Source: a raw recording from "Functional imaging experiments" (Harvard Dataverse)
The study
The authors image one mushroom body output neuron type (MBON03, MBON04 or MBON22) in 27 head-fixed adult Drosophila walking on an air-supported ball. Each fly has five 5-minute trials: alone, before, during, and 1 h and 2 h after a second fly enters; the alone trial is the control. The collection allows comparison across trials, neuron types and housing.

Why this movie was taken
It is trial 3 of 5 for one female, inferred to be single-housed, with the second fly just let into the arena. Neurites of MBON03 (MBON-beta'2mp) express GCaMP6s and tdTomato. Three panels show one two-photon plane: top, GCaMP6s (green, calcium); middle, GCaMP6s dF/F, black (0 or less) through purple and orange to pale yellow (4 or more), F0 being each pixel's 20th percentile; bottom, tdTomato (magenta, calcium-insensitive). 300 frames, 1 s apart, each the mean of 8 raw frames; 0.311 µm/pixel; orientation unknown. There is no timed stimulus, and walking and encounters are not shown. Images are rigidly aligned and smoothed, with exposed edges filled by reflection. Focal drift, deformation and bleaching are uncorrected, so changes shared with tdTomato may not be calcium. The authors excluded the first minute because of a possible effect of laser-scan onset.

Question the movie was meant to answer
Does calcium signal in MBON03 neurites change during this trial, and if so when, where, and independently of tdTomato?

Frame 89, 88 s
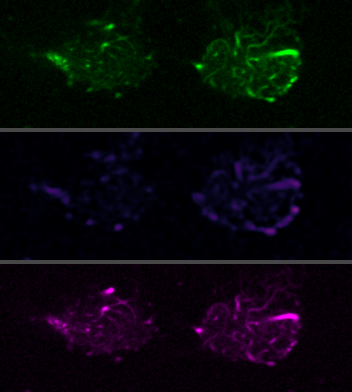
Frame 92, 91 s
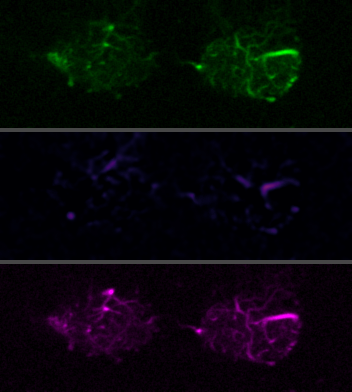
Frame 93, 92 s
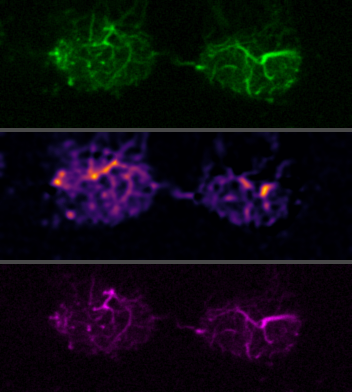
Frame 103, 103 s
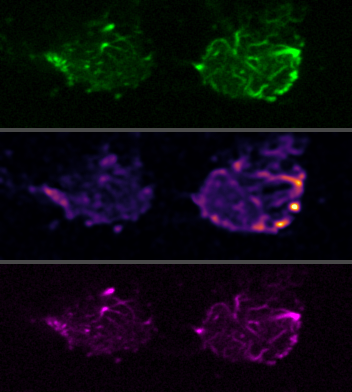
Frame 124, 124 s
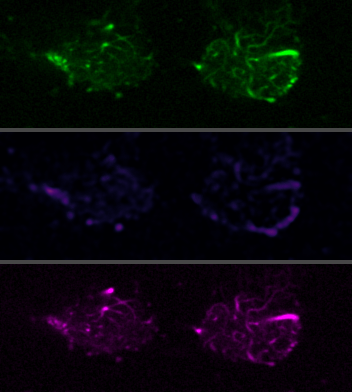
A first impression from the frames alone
Abrupt arbor-wide calcium rise at 92 s, within one frame of a brain displacement. Seen: from 91 to 92 s GCaMP6s nearly doubles over the larger arbor while tdTomato gains only about a tenth. The smaller arbor brightens by over a quarter while its tdTomato dims slightly. The mesh stays raised to about 97 s in a later, nearly still slice. At 181 s almost the same slice returns with a dark mesh, so position alone cannot explain the rise. It is the largest and fastest event after the excluded first minute; most other rises take several seconds. Inference: a brief burst of shared synaptic input, possibly tied to a body movement or an encounter. Behaviour is not shown, and the slice changes in the same second.

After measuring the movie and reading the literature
Sudden whole-arbor calcium bursts accompany fly brain shifts
In one fly, a memory-centre output neuron's calcium signal roughly doubled within about a second as its brain shifted under the microscope, and 22 of 35 such rises in five recordings, some made before a second fly entered, fell near a similar shift.

What could not be tested comes first: walking and encounters are not shown, the raw 8 Hz frames were unavailable, and only one fly could be opened. Cause is therefore inference.

MBON03 reads out the beta'2 compartment of the mushroom body. At about 92 s both of its arbors brighten in the same second that the brain shifts. Did the neuron become more active, or did the microscope look at another slice?

The calcium really rose. From frame 92 to 93 GCaMP6s doubles in the left arbor while tdTomato gains 15%; on the right it gains 28% while tdTomato loses 10%. The mesh-only ratio goes from 0.72 to about 1.54 on the left and from 1.01 to about 1.65 on the right. The refuting test failed to refute it: frames 92 and 95 show nearly the same slice, yet the left ratio doubles, and of 13 frames in the frame-93 slice, frame 93 has the highest ratio on both sides. Its closest match, frame 192, is intermediate. Focus explains some bright branches in the dF/F panel. Averaging eight raw frames may blend slices in frame 93 and hides the order of events, but cannot produce the elevated frames that follow.

The event is not unique. Across five trials of this fly there are 35 abrupt left-arbor rises, 10 of them in the two trials without a companion. Of the 35, 22 fall among the 20% most displaced frames, where 7 are expected; 13 do not. Of 38 excursions, 24 are followed by a rise and 14 are not, frames 181-183 included. A circular-shift test supports the coincidence in each movie, weakly during (0.027, or 0.072 without the 92 s event) and at 1 h (0.045; an earlier test gave 0.16). Generic motion measures were mixed, and the displaced-slice measure was chosen afterwards. Displacement precedes calcium by a frame in this and two other large bursts, but not consistently overall, and a 2 h burst is mainly one-sided.

The most economical reading is a recurring movement- or arousal-related burst. A specific encounter is not supported and cannot be excluded. Larger jumps with a companion are confounded by trial order.

The nearest result I opened is whole-brain walking-related activity (PMC10168698); odour responses of the same neuron were imaged in PMC4416108. What remains new is small: in one fly, MBON03 rises tend to coincide with brain shifts. The source paper was not found; the record reports no such event. The archive's raw frames and treadmill data could settle the order.

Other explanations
1. Focal shift exposing brighter-ratio processes. For: the slice changes in the same second; bright thick-branch dF/F spots at frame 93 also appear, dimmer, at frames 181-183; frame 192 in the same slice has ratio 1.14. Against: frame 93 is highest of 13 slice-matched frames, and the rise persists once the slice returns. Explains some frame-93 texture, not the rise. About 4%.
2. Laser, detector or display change. Against: right tdTomato falls while left rises; background moves about one grey level; the signal decays over seconds. About 1%.
3. An encounter with the second fly. For: the three largest one-frame left rises (x1.93, x1.92, x1.66) are all in trials with a companion. Against: 10 of 35 rises occur in the two trials without one, 7 of those 10 in displaced frames; trial order and bleaching are confounded. Cannot be tested here. About 10%.
4. Chance coincidence of spontaneous calcium fluctuation and motion at 92 s. For: 13 of 35 rises and 14 of 38 excursions occur without the other. About 20%.
5. A startle (air, scanner, touch) driving both movement and calcium. Not separable from the main explanation.

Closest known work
Nearest: PMC10168698 (Aimon 2023; opened at passages). Same: broad brain activity at walking, starting in most regions at or after walk onset. Differs: no MBON03-specific recording in the passages read, displacement not used as an event, no social setting. It cites Siju 2020 and Zolin 2021 for mushroom body dopamine neurons tracking walking (neither opened).
PMC4416108 (Owald 2015; opened at passages): two-photon GCaMP6m in MBON-beta'2mp dendrites. Same neuron; odour-evoked rather than spontaneous.
PMC12214772 (CRASH2p 2025; opened at passages): green/red ratioing against motion. Same control; larva, other circuit.
PMC7582864 (opened; no match for MBON, GCaMP, two-photon or beta'2): abstract reports social experience activating gamma lobe; different cells.
What is left as new: only that, in one fly, abrupt MBON03 rises tend to coincide with brain displacement.

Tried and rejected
Displacement leading calcium: rejected as a general claim. It leads by one frame at 92 s, at 2 h frame 269 and at 1 h frame 109, but these were chosen as large events, and the best lag over whole movies is inconsistent (left: +3 alone, +1 before, 0 during, -1 at 1 h, 0 at 2 h).
Symmetry: not general. The 2 h frame 269 burst is mainly left (right x1.40 over 3 frames).
Nearest-slice prediction to correct focus: R2 -0.26 to 0.13, so slice explains little, but the corrector is poor.
Generic displacement: onsets near top-15% motion were mixed, left 1.0, 0.56, 0.71, 0.30, 0.60 against base 0.30-0.37; 1 h was below base. The displaced-slice measure was chosen afterwards.
After-displacement-peak averages were above chance in during and 2 h left (0.996) but not alone, before or 1 h.
Same-slice pairs 3 s apart: left rises in 94, 81, 80% with an excursion (alone, during, 2 h), but 44% before and 40% at 1 h, against 22-35% without; pairs overlap.
Rank correlation of displacement with rises: positive in all five, not significant on the right in alone (0.12) and 1 h (0.08).
Left tdTomato stays about 10% high after frame 93; green bleed-through not separated.
Averaging: each frame is a mean of 8 raw frames, rigidly aligned. This can mix slices within frame 93 and hides sub-second order, but cannot create the rise sustained over frames 94-98.

